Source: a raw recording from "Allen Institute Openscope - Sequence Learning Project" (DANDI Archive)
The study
Head-fixed mice on a running wheel passively watch three 2 s greyscale natural movie clips (A, B, C) while a multi-plane two-photon microscope images four visual cortical areas at two depths each. Sessions in random order precede and follow training on the fixed sequence A-B-C. The study asks whether cortical neurons come to predict a learned sequence, and whether this is common to several areas.

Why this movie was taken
It is one of many recordings, not chosen for what it shows; random order, no earlier training on record. Awake male mouse 686381, 118 days, Cux2-CreERT2;Camk2a-tTA;Ai93(GCaMP6f), 56 min into the session; V1, 289 µm deep. GCaMP6f in upper-layer excitatory neurons brightens when a cell fires. Left: fluorescence. Right: dF/F against each pixel's median in this clip, 0 to +31%; flickering speckle is noise. 142 frames over 59.32 s (about 0.42 s apart), each averaging 4 raw frames; 1.21 µm pixels; motion-corrected, smoothed. Onsets (s): B -1.2, grey 0.8, A 2.8, A 4.8, C 6.8, grey 8.8, grey 10.8, A 12.8, B 14.8, B 16.8, B 18.8, A 20.8, C 22.8, C 24.8, B 26.8, A 28.8, grey 30.8, B 32.8, A 34.8, grey 36.8, B 38.8, B 40.8, B 42.8, A 44.8, grey 46.8, C 48.8, B 50.8, C 52.8, C 54.8, A 56.8, A 58.8. Running: 28-58 cm/s (3 s means), except 4 at 30-33 s. Steadily bright cells are muted in dF/F.

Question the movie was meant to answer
Which cells change brightness, when, and is there any relation to the clips, grey screen or running?

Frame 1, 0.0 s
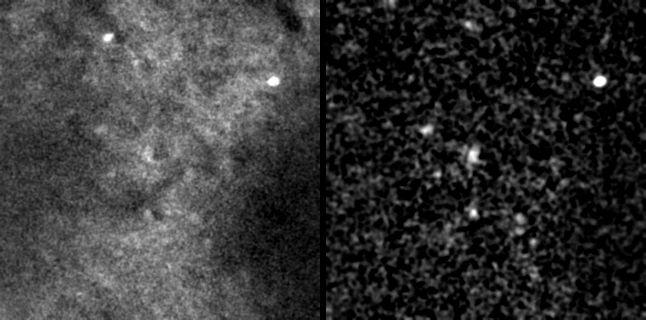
This is a thin optical plane of mouse V1, 289 µm down, probably near the layer 2/3-4 border, where Cux2-lineage excitatory neurons carry GCaMP6f. When such a neuron spikes, calcium enters through voltage-gated channels, binds the sensor and brightens the soma. The rise is quick, but the decay takes several hundred milliseconds or more, so at 0.42 s per frame bursts blur into one event. Retinal drive arrives through the thalamus and is shaped by recurrent circuits, local inhibition and feedback. In mouse V1, running often raises gain. With the clips in random order and no earlier training on record, the movie probes sensory and spontaneous responses before any learned prediction.

The mouse is running and clip B is 1.2 s old. Activity is sparse: one neuron near the upper-right vessel shadow is far above its median, while a central cell, one up and to its left, one below it and a fainter neighbouring pair are moderately raised. Another very bright soma in the fluorescence shows no matching dF/F rise, so it is near its usual level, whether from steady calcium or heavy expression. Most other somata are lost in the diffuse glow, probably largely neuropil, crossed by dark vessel shadows. One frame cannot separate a response to B from running or spontaneous firing.

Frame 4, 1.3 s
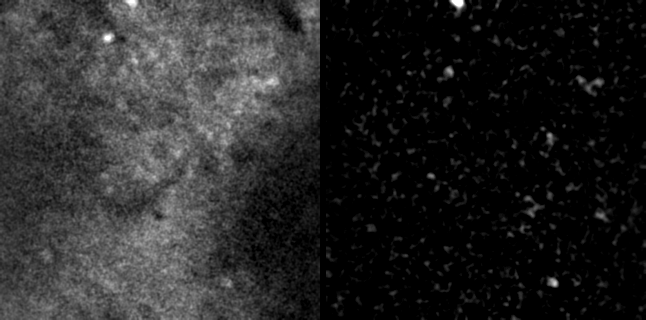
The active set turns over within about a second, as expected if each neuron fires a short burst and then clears its calcium. The neuron near the upper-right vessel shadow drops from far above its median to barely raised in one 0.4 s step, near the fast end for GCaMP6f, so its burst had probably just ended. The central cell fades more gradually. A neuron to its lower left rises by 0.4 s, peaks near 0.8 s and then fades; because it began rising before the grey screen, grey cannot have triggered it.

At 1.3 s, half a second into grey, a neuron at the top edge jumps strongly and a smaller one at lower right rises. These could be clip-offset responses or chance firing; one transition cannot tell. The diffuse dF/F background also falls, perhaps because shared neuropil input weakened as the clip ended, though a slight focus shift could look similar. The mouse runs throughout, so starting or stopping explains none of this.

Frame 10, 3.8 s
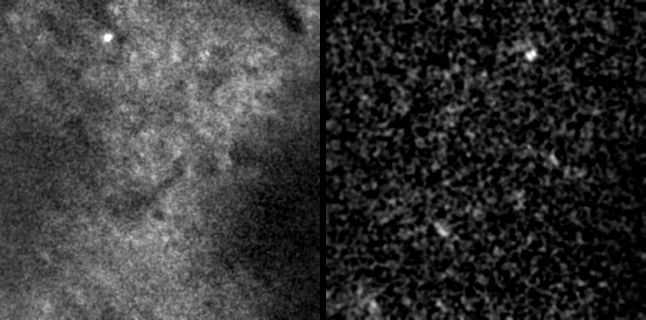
Under grey, the local network falls nearly silent, then starts to re-engage after clip A begins at 2.8 s. The top-edge neuron peaks at 1.7 s, dims at 2.1 s, is still moderately raised (about 13%) at 2.5 s and reaches its median by 2.9 s, consistent with a burst ending and calcium clearing. The neuron below the upper-right vessel shadow, the same soma that was brightest at 0.0 s during B, rises slightly again at 1.7 s and is gone at 2.1 s, so it fires under more than one condition. The lower-right cell has already faded.

Diffuse dF/F returns around 2.9 s, first in the lower field, then spreads across the plane by 3.8 s, probably reflecting visually driven activity in shared axons and dendrites. About 1 s into A, a neuron in the upper right-of-centre jumps within one frame and another left of centre, lower down, rises more weakly. Their delay could reflect a preferred feature appearing later in the clip, or chance. The second A, at 4.8 s, offers an early test of repeatability; sustained running alone does not explain the timing.

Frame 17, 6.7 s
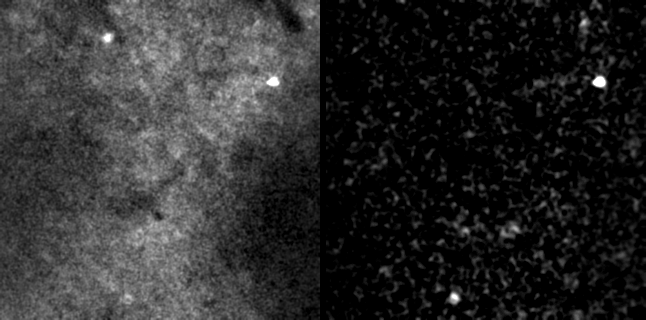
V1 re-engages after the second A, but mostly with different neurons, so the first candidate A response does not repeat cleanly. The upper right-of-centre neuron fades by 4.2 s and is gone at 4.6 s, as calcium clears after a burst; about 1.1 s into the second A (5.9 s) it stays silent. A top-left neuron rises only at 4.2 s.

A better candidate lies below the upper-right vessel shadow: it is faintly raised at 4.6 s (12%), quiet at 5.0 s, then very strongly raised at 6.7 s. Those rises fall 1.8 and 1.9 s into successive A's and precede C, so a late feature of A may drive it, with variable spiking. It is, however, the same soma that was brightest at 0.0 s, 1.2 s into B, so it is not exclusive to A, and two trials allow coincidence. A neuron near the bottom edge joins it, while one at the right edge is bright only at 6.3 s.

Diffuse dF/F rises again just after A onset (5.0 s) and is low by 5.9 s, which strengthens a link to the visual stimulus, although screen light could contribute. Running persists throughout.

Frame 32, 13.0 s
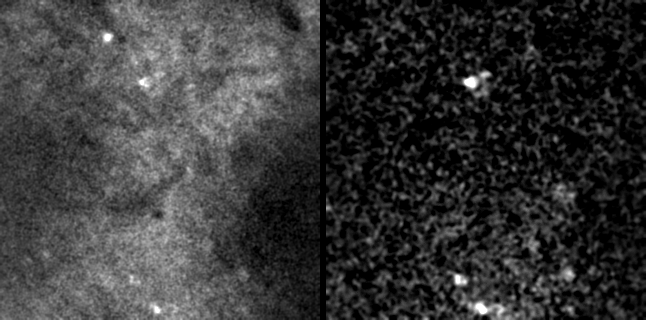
V1's shared activity falls with grey and returns with A, while a small, changing set of neurons fires in both. Diffuse dF/F is only patchily raised near the centre 0.8 s into C (7.6 s), with the whole plane still near its median; it is lowest in grey at 10.1 s and raised across the plane 0.2 s into A (13.0 s). This is the third A onset with a rise, so a fast shared visual drive to neuropil is more likely, though screen light could mimic it.

A neuron just below the central vessel shadow and one at lower right jump 1.2 s into C (8.0 s). The candidate late-A neuron has faded by 7.6 s but fires again at 8.4 s (about 23%), late in C; with its 0.0 s burst in B, it has now fired in all three clips. A neighbour just below it is bright at 8.8 s.

The top-edge neuron bursts again in grey, 0.5-0.9 s after C ends (9.3-9.7 s), the same phase as after B at 1.3-1.7 s. A clip-offset or grey response becomes more likely for this cell. Several left-field neurons flare at 9.3 s, and two well-separated somata are strongly raised from 11.4 s, probably from spontaneous or internally driven firing.

At 13.0 s an upper-central neuron and two near the bottom edge are very bright, having been close to their medians at 12.6 s, so the switch to A probably recruited them. One of the bottom-edge pair was also weakly raised just after the first two A's. Running continues throughout.

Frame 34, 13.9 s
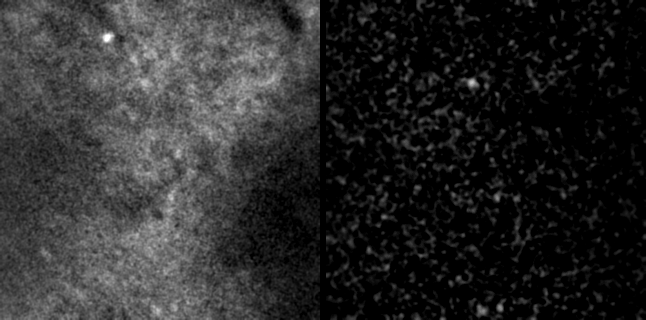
The network quiets during clip A: three neurons bright just after onset stop bursting and clear their calcium, with no clear replacements. The upper-central neuron stays strongly raised 0.7 s into A, then drops to a faint rise by 1.1 s. The two near the bottom edge are already dimming at 0.7 s and almost at their medians by 1.1 s. The upper-central cell therefore probably fired longer or more strongly. Their shared start at A onset favours the clip as the trigger, but one trial cannot exclude spontaneous firing.

Diffuse dF/F falls within 0.4 s of its early-A high and stays low, as in the second A. This suggests a transient onset response in neuropil, perhaps curtailed by inhibition or adaptation, although the first A's signal lasted longer. Vessel shadows keep their contrast, so loss of focus is an unlikely cause. The first A's upper right-of-centre neuron again fails to respond about 1 s in, weakening that candidate. Running continues, so its onset or offset cannot explain the decline.

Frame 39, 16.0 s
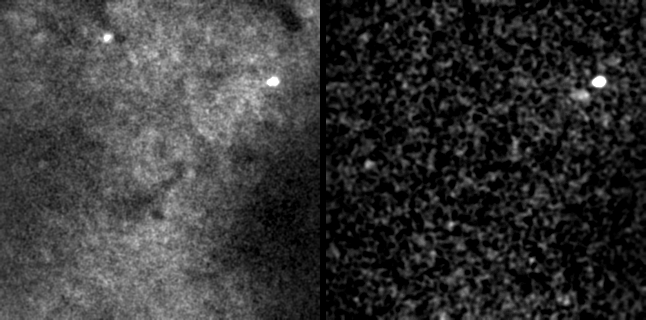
One V1 neuron fires a strong, prolonged burst that begins late in clip A and carries into B. The soma below the upper-right vessel shadow is silent at 13.9 s, far above its median by 14.3 s (1.1-1.5 s into A), and still bright at 16.0 s. It is the candidate late-A cell, which has now responded late in all three A's. That strengthens the case for a late feature of A, though this onset is somewhat earlier and the cell has also fired in B (0.0 s) and late in C (8.4 s). Anticipation of B is unnecessary: the order is random, and the 6.7 s burst preceded C. The signal sits at its display ceiling from 14.7 to 16.0 s. Because this cell lost about two-thirds of its rise in one 0.4 s step after its first burst, it probably kept spiking into B rather than clearing slowly.

Diffuse dF/F is low at 14.3-14.7 s and climbs through 15.1-16.0 s after B onset, more slowly than during the later A's, perhaps as recurrent input builds. A central neuron flickers on weakly at 15.1 s, and a neighbour at the bursting cell's lower left rises at 16.0 s. Running is sustained, so it does not explain this timing.

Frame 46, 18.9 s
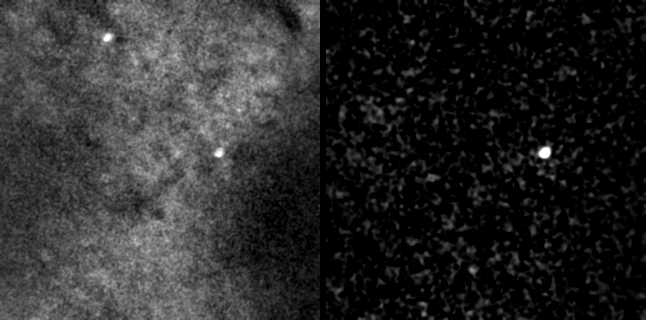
Several V1 neurons now show repeatable timing near the end of B. A right-of-centre and a left-of-centre cell are silent 1.6 s into one B, strongly raised together as it ends (16.8 s), and near their medians by 17.7 s. The same cells rise again at 18.5 s, 1.7 s into the next B: the left moderately, the right faintly before becoming very bright at 18.9 s. The left cell had also peaked as the first B ended (0.8 s), with the right one slightly raised. A cell near the right edge gives a smaller rise late in each B (16.4 and 18.1-18.5 s). Shared late-B features are the simplest explanation, with spike counts varying between trials; a transition response or coincidence remains possible. An upper-central neuron bursts only at 17.2 s, after the first of these endings.

The candidate late-A cell fades from 16.0 to 16.8 s. Decay that quick suggests its spiking continued into B, so late A alone may not explain that burst.

Diffuse dF/F is raised 1.3-1.6 s into both B's (16.4, 18.1 s) and falls around their ends, suggesting clip-locked neuropil input, distinct from the fast A-onset rise. Running is sustained, so starting or stopping cannot set this timing.

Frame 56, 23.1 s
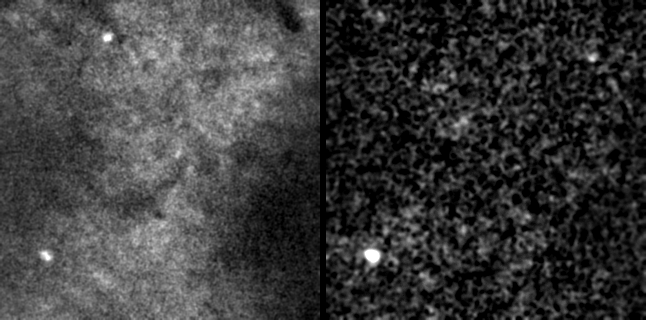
V1's population input again follows the clips, while its late-B cells respond unevenly. The right-of-centre late-B neuron, still decaying at 19.8 s, rises only slightly late in the third B (about 14% at 20.6 s) and is not raised at 21.0 s, though it was very bright at the same phase of the previous B. The left-hand cell stays silent. The shared late-B response therefore varies greatly between repeats. The right-edge cell is more regular, with a small rise 1.4-1.8 s into this B (20.2-20.6 s). A bottom-left neuron bursts at 20.2 s and fades by 21.0 s, and the cell below the central vessel shadow, earlier bright in C, fires 0.7 s into A (21.5 s).

The late-A candidate is silent through the end of the fourth A. The faint rise below the upper-right vessel shadow at 23.1 s comes from a different soma, about 30 µm away.

Diffuse dF/F rises modestly at A onset (21.0 s), is lowest at 22.7 s and rises strongly 0.3 s into C, so a fast onset rise is not specific to A; screen light remains possible. A lower-left neuron, silent at 22.3 s, is already very bright at 22.7 s while shared input is still low, so its burst probably began at the end of A rather than in response to C. Running continues throughout.

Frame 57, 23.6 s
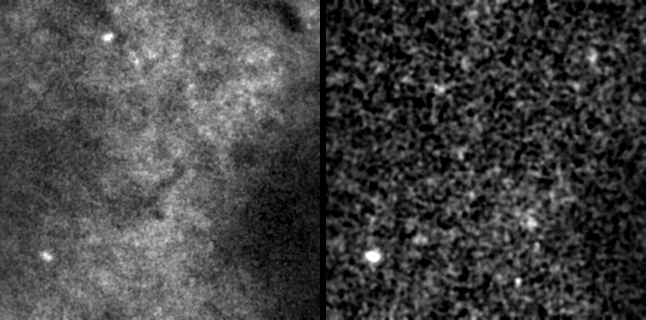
Shared V1 input is still climbing 0.8 s into C, while the lower-left neuron is past the peak of its burst. Its soma is still far above its median but smaller in dF/F and dimmer in raw fluorescence than at 23.1 s (about 59 to 46%), as expected if spiking has slowed and calcium is clearing. Because it was already bright at 22.7 s, C probably did not start this burst.

Diffuse dF/F reaches 5-6% above its median across the plane, the strongest shared rise so far. At the same phase of the first C (7.6 s) it was only patchy near the centre, so the size of any C-driven neuropil response varies greatly between trials. It outlasts the onset, unlike the quick fall in the later A's, though screen light could contribute.

The faint soma below the upper-right vessel shadow persists, so weak activity there is more likely than noise. Two small lower-right spots emerge, but they are too weak to call bursts from one frame. Running continues unchanged.

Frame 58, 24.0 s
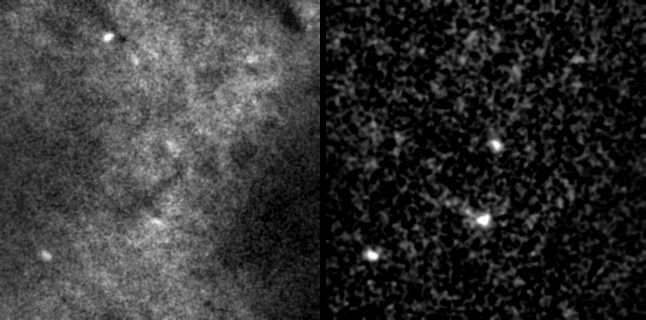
V1's active set changes about 1.2 s into C: two new neurons burst as the shared input weakens. A central soma and another below it, beside the central vessel shadow, are near their medians at 23.6 s and far above them by 24.0 s. Both also brighten in raw fluorescence, so each probably fired several spikes within this 0.4 s step. The lower one had jumped at the same phase of the first C (8.0 s), so a feature in mid-C may drive it; its firing in A at 21.5 s shows it is not exclusive to C, and coincidence is possible. The next C starts at 24.8 s, making about 26.0 s a useful test.

The lower-left neuron keeps shrinking in dF/F, consistent with calcium clearing after its burst. Diffuse dF/F falls across the plane, so these somata are not simply following neuropil. The faint soma below the upper-right vessel shadow and the lower-right spots fade, leaving no sign of sustained bursts. Running continues, so its onset or offset explains none of this.

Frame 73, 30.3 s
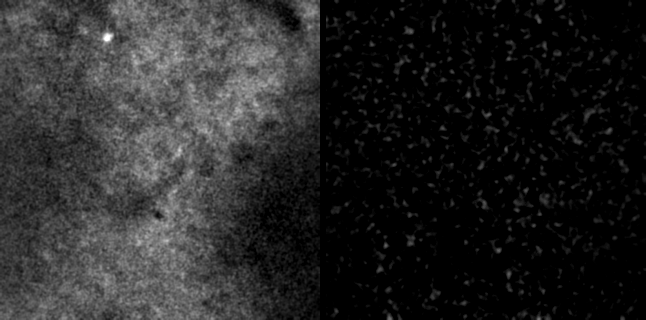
V1 gives its clearest single-cell repeat so far during C. The neuron beside the central vessel shadow has largely cleared by 25.2 s and is strongly raised again at 26.1 s, 1.3 s into the next C, matching its phase at 8.0 and 24.0 s. A mid-C feature probably drives it in all three C's so far, although it also fired once in A. Its former central partner stays silent. A lower-left-of-centre neuron and an upper-left one both burst from 25.7 s, about 0.9 s into C; the upper-left one rises weakly again early in A (29.0-29.4 s), so its firing is not specific to C. The lower-left neuron, nearly cleared, brightens again at 26.5 s, suggesting renewed spiking.

Near the end of B (28.6 s) the left-hand late-B cell, the right-edge cell and one in the top-right corner rise together modestly, while the right-of-centre cell stays silent. Late B therefore recruits part of the same group.

Shared neuropil input is high early in C, low at 26.1 s and moderately raised 1.4 s into B, repeating earlier phases. By 30.3 s nearly all activity is gone, and the late-A candidate fails again. Running falls to about 4 cm/s around now, so gain may have dropped, but 14.3 and 22.3 s were also quiet 1.5 s into A apart from single cells, despite running.

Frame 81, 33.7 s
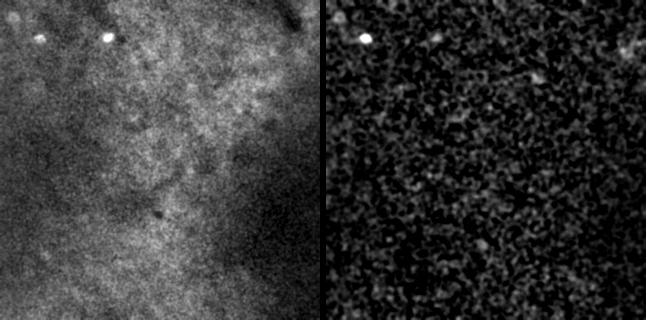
V1 stays nearly quiet as the mouse slows to about 4 cm/s under grey, then re-engages once B has begun (32.8 s). Slowing does not silence every cell: by 31.6 s, in grey, the steadily bright upper-left soma rises far above its median, then fades over about 2 s. This suggests a burst followed by calcium clearance, and shows its sensor can still report activity, although a small brain movement as running changed could contribute. Three weaker lower-field spots at 31.6 s are gone by 32.0 s.

Two neighbours near the top-left corner then fire in turn. The corner cell is very bright 0.4 s into B and dims by 33.7 s, as the other jumps from faint to very strong. Successive features of B could recruit them, but one trial allows chance.

Diffuse dF/F rises across the plane 0.9 s into B. Because running also resumes around 33 s, visual drive, locomotor gain and movement cannot be separated here.

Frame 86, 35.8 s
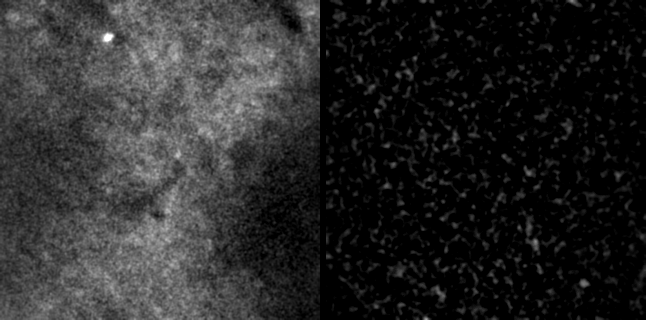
V1 engages in mid-to-late B, then falls nearly silent during A, even though the mouse is running again. The bright neuron near the top-left corner drops most of the way to its median between 33.7 and 34.1 s. Clearance that fast suggests its burst was already over.

The upper-central neuron that burst at 17.2 s rises 1.3 s into B (34.1 s), and a close neighbour and two neurons near the right edge join it at 1.7 s (34.5 s); all vanish within the next 0.4 s. The lower right-edge neuron is the one that rose late in the earlier B's, so it is becoming the most regular late-B cell. The left-hand late-B cell starts weakly with them, peaks around the switch to A (34.9 s) and fades by 35.8 s, partly reviving that candidate. The right-of-centre cell rises only faintly.

Diffuse dF/F falls from its mid-B high through A onset and is lowest 1.0 s into A. The fast onset rise is therefore not reliable, which also argues against screen light as its sole cause. Recent drive during B may have adapted or inhibited the network.

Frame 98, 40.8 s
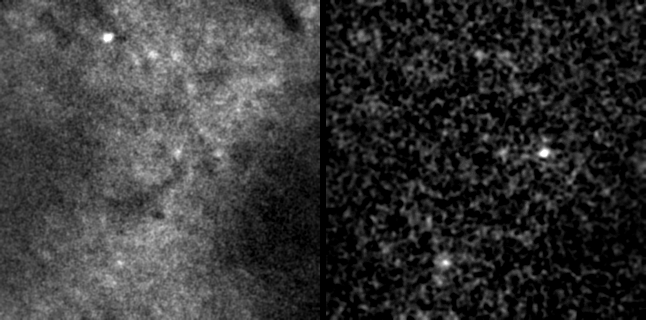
V1 stays nearly silent through late A, then re-engages under grey before B begins. The late-A candidate fails again 1.8 s into A (36.6 s). By 37.4 s, in grey, the steadily bright upper-left soma and a lower-field neuron are raised; both are largely back down by 38.3 s, as calcium clears. A lower left-of-centre neuron then rises to about 24% at 38.7 s, still under grey, as it also did in the grey at 11.4 s. Diffuse dF/F, lowest at 37.4 s, has begun to recover toward the lower right by 38.3 s, so internally driven input or offset effects can raise it without a clip.

Neurons then fire at different phases of B: a lower-right cell is moderately raised at 0.3 s, one right of centre in the lower field is very bright at 1.2 s and gone by 2.0 s, when a higher right-of-centre neuron and a lower-left one have taken over. That right-of-centre neuron is the late-B cell of 16.8 and 18.9 s, which revives its candidacy though not its reliability: it was silent as the B's at 26.8 and 32.8 s ended, apart from a faint late rise. Diffuse dF/F is still raised as this B ends, so the earlier end-of-B fall is not consistent. Running continues throughout.

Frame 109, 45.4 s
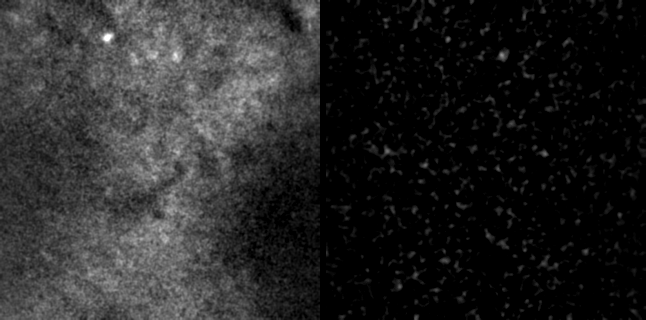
One V1 neuron repeats its end-of-B burst strongly. The right-of-centre cell, already bright as the first B ended (40.8 s), has largely cleared by 41.7 s. It is little raised 1.7 s into the second B (42.5 s), then very strongly raised at 42.9 s, just past its end. It is the cell that burst at 16.8 and 18.9 s, so a feature near the end of B probably drives it, though not on every trial. It fades over the next second and shows no new burst 1.8 s into the third B or by 45.4 s.

The right-edge cell, weaker but more regular, rises 1.7 s into the second B (42.5 s) and is back down by 43.3 s; it misses the third B. The top-right corner cell rises late in both the second and third B (42.5, 44.6 s).

An upper-central pair is also bright at 42.9 s. Its right member is the cell seen at 34.1-34.5 s, but its left member is a different soma from that earlier pair. The right member alone stays bright, brightening again at 44.2 s, 1.4 s into the third B, suggesting renewed spiking, and clears only after 45.0 s. A lower-right cell joins late in B, but not at 45.4 s.

Diffuse dF/F is raised in mid-to-late B, then falls well below its median 0.6 s into A, another quiet A despite sustained running. Waning drive, inhibition or adaptation after B could explain it.

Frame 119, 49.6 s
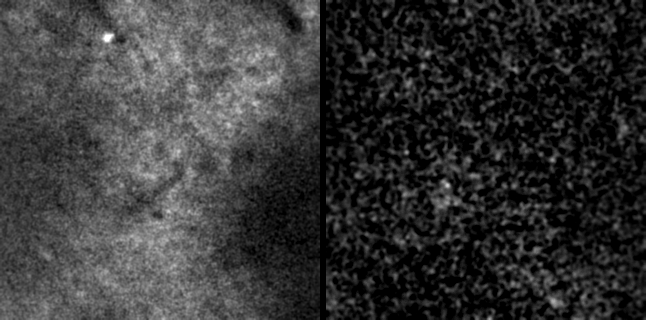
V1 recruits a few neurons in A and under grey, then shared activity rises across the plane during C. The right-of-centre late-B cell fires modestly 1.1 s into A (about 16% at 45.9 s), so it is not exclusive to the end of B. A neuron just below the central vessel shadow is strongly raised 1.9 s into A (46.7 s), having been silent at 46.3 s, and has mostly cleared by 47.5 s. It is the mid-C candidate, so it is not specific to C. The right member of the upper-central pair is also bright at 47.1 s. The late-A candidate again shows no burst.

A central cell and one to its right are moderately raised in grey at 47.5 s and gone by 48.4 s. A left-of-centre neuron is then weakly raised at 48.4 s and very bright at 48.8 s. It started before C, so C did not trigger it; spontaneous or internally driven firing is more likely. By 49.6 s it has largely faded.

Diffuse dF/F, at its lowest of the movie in late grey (48.0-48.4 s, about 5% below its median), is broadly raised 0.8 s into C, as at 23.6 s and far more clearly than at 7.6 s. The contrast between grey and clip is now stronger evidence of visual drive than the size of any one C response. Running continues, so its onset or offset sets none of this.

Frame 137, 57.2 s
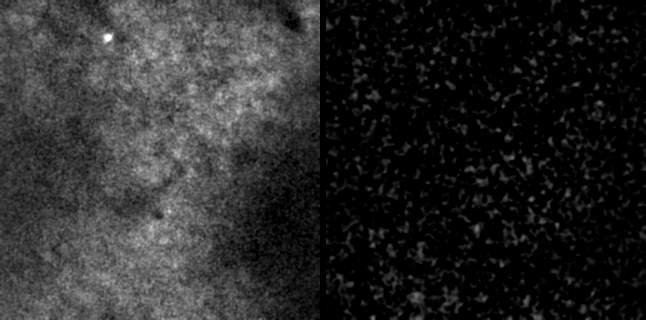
V1 passes activity through a different few neurons in each clip, then falls nearly silent in A. The right member of the upper-central pair is far above its median at 50.9 s, 0.1 s into B, so its firing probably began around the switch from C. It dims by 51.7 s and jumps back at 52.2 s, 1.4 s into B, which shows renewed spiking at a phase where it also rose at 34.1 and 44.2 s; it has cleared by 53.4 s. The right-edge cell rises 1.8 s into this B (52.6 s), as in most earlier B's.

A top-left cell rises modestly 0.2-0.3 s into both C's (53.0, 55.1 s). It did the same early in the C's at 7.2, 23.1 and 25.2 s, though not at 49.2 s, so it is probably driven by the start of C. During the first of these C's firing then passes quickly between cells: two central somata are bright at 53.4 s, two left of centre at 53.9 s, and several central ones at 54.3 s. The left member of the upper-central pair bursts 0.3 s into the second C (55.1 s). At 56.0 s, 1.2 s in, a right-of-centre neuron, not the late-B cell, and the mid-C candidate are raised. That candidate has now fired at this phase in four of six C's, missing those at 48.8 and 52.8 s.

Diffuse dF/F is raised 1.4 s into B and low 1.2 s into the last C. It is low again 0.4 s into A, so the fast A-onset rise fails again. Running continues.

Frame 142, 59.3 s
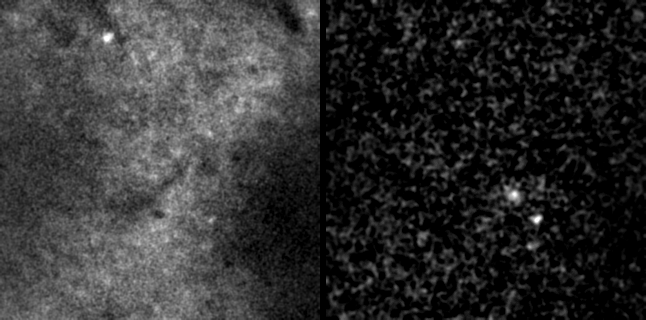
Most V1 neurons stay silent through this A, then a few fire around the switch to the next A. Diffuse dF/F rises modestly but late, 0.8 s into the clip (57.6 s), rather than at its onset. Small somata in the lower field rise 1.7 s into the clip (58.5 s). A right-of-centre neuron in the lower field, little raised then, is far above its median at 58.9 s and clearly brighter in raw fluorescence. The second A is only 0.1 s old, so spiking probably began in late A. By 59.3 s it has dimmed sharply, consistent with a short burst ending, while a neighbour up and to its left rises. A top-left corner cell and one left of centre appear only at 58.9 s.

The late-A candidate is silent again, so its responses to the first three A's have not been repeated since. Diffuse dF/F is slightly raised around the new onset, most in the lower left. Shared input thus follows the screen more dependably than most single cells do, and sustained running sets none of this timing.

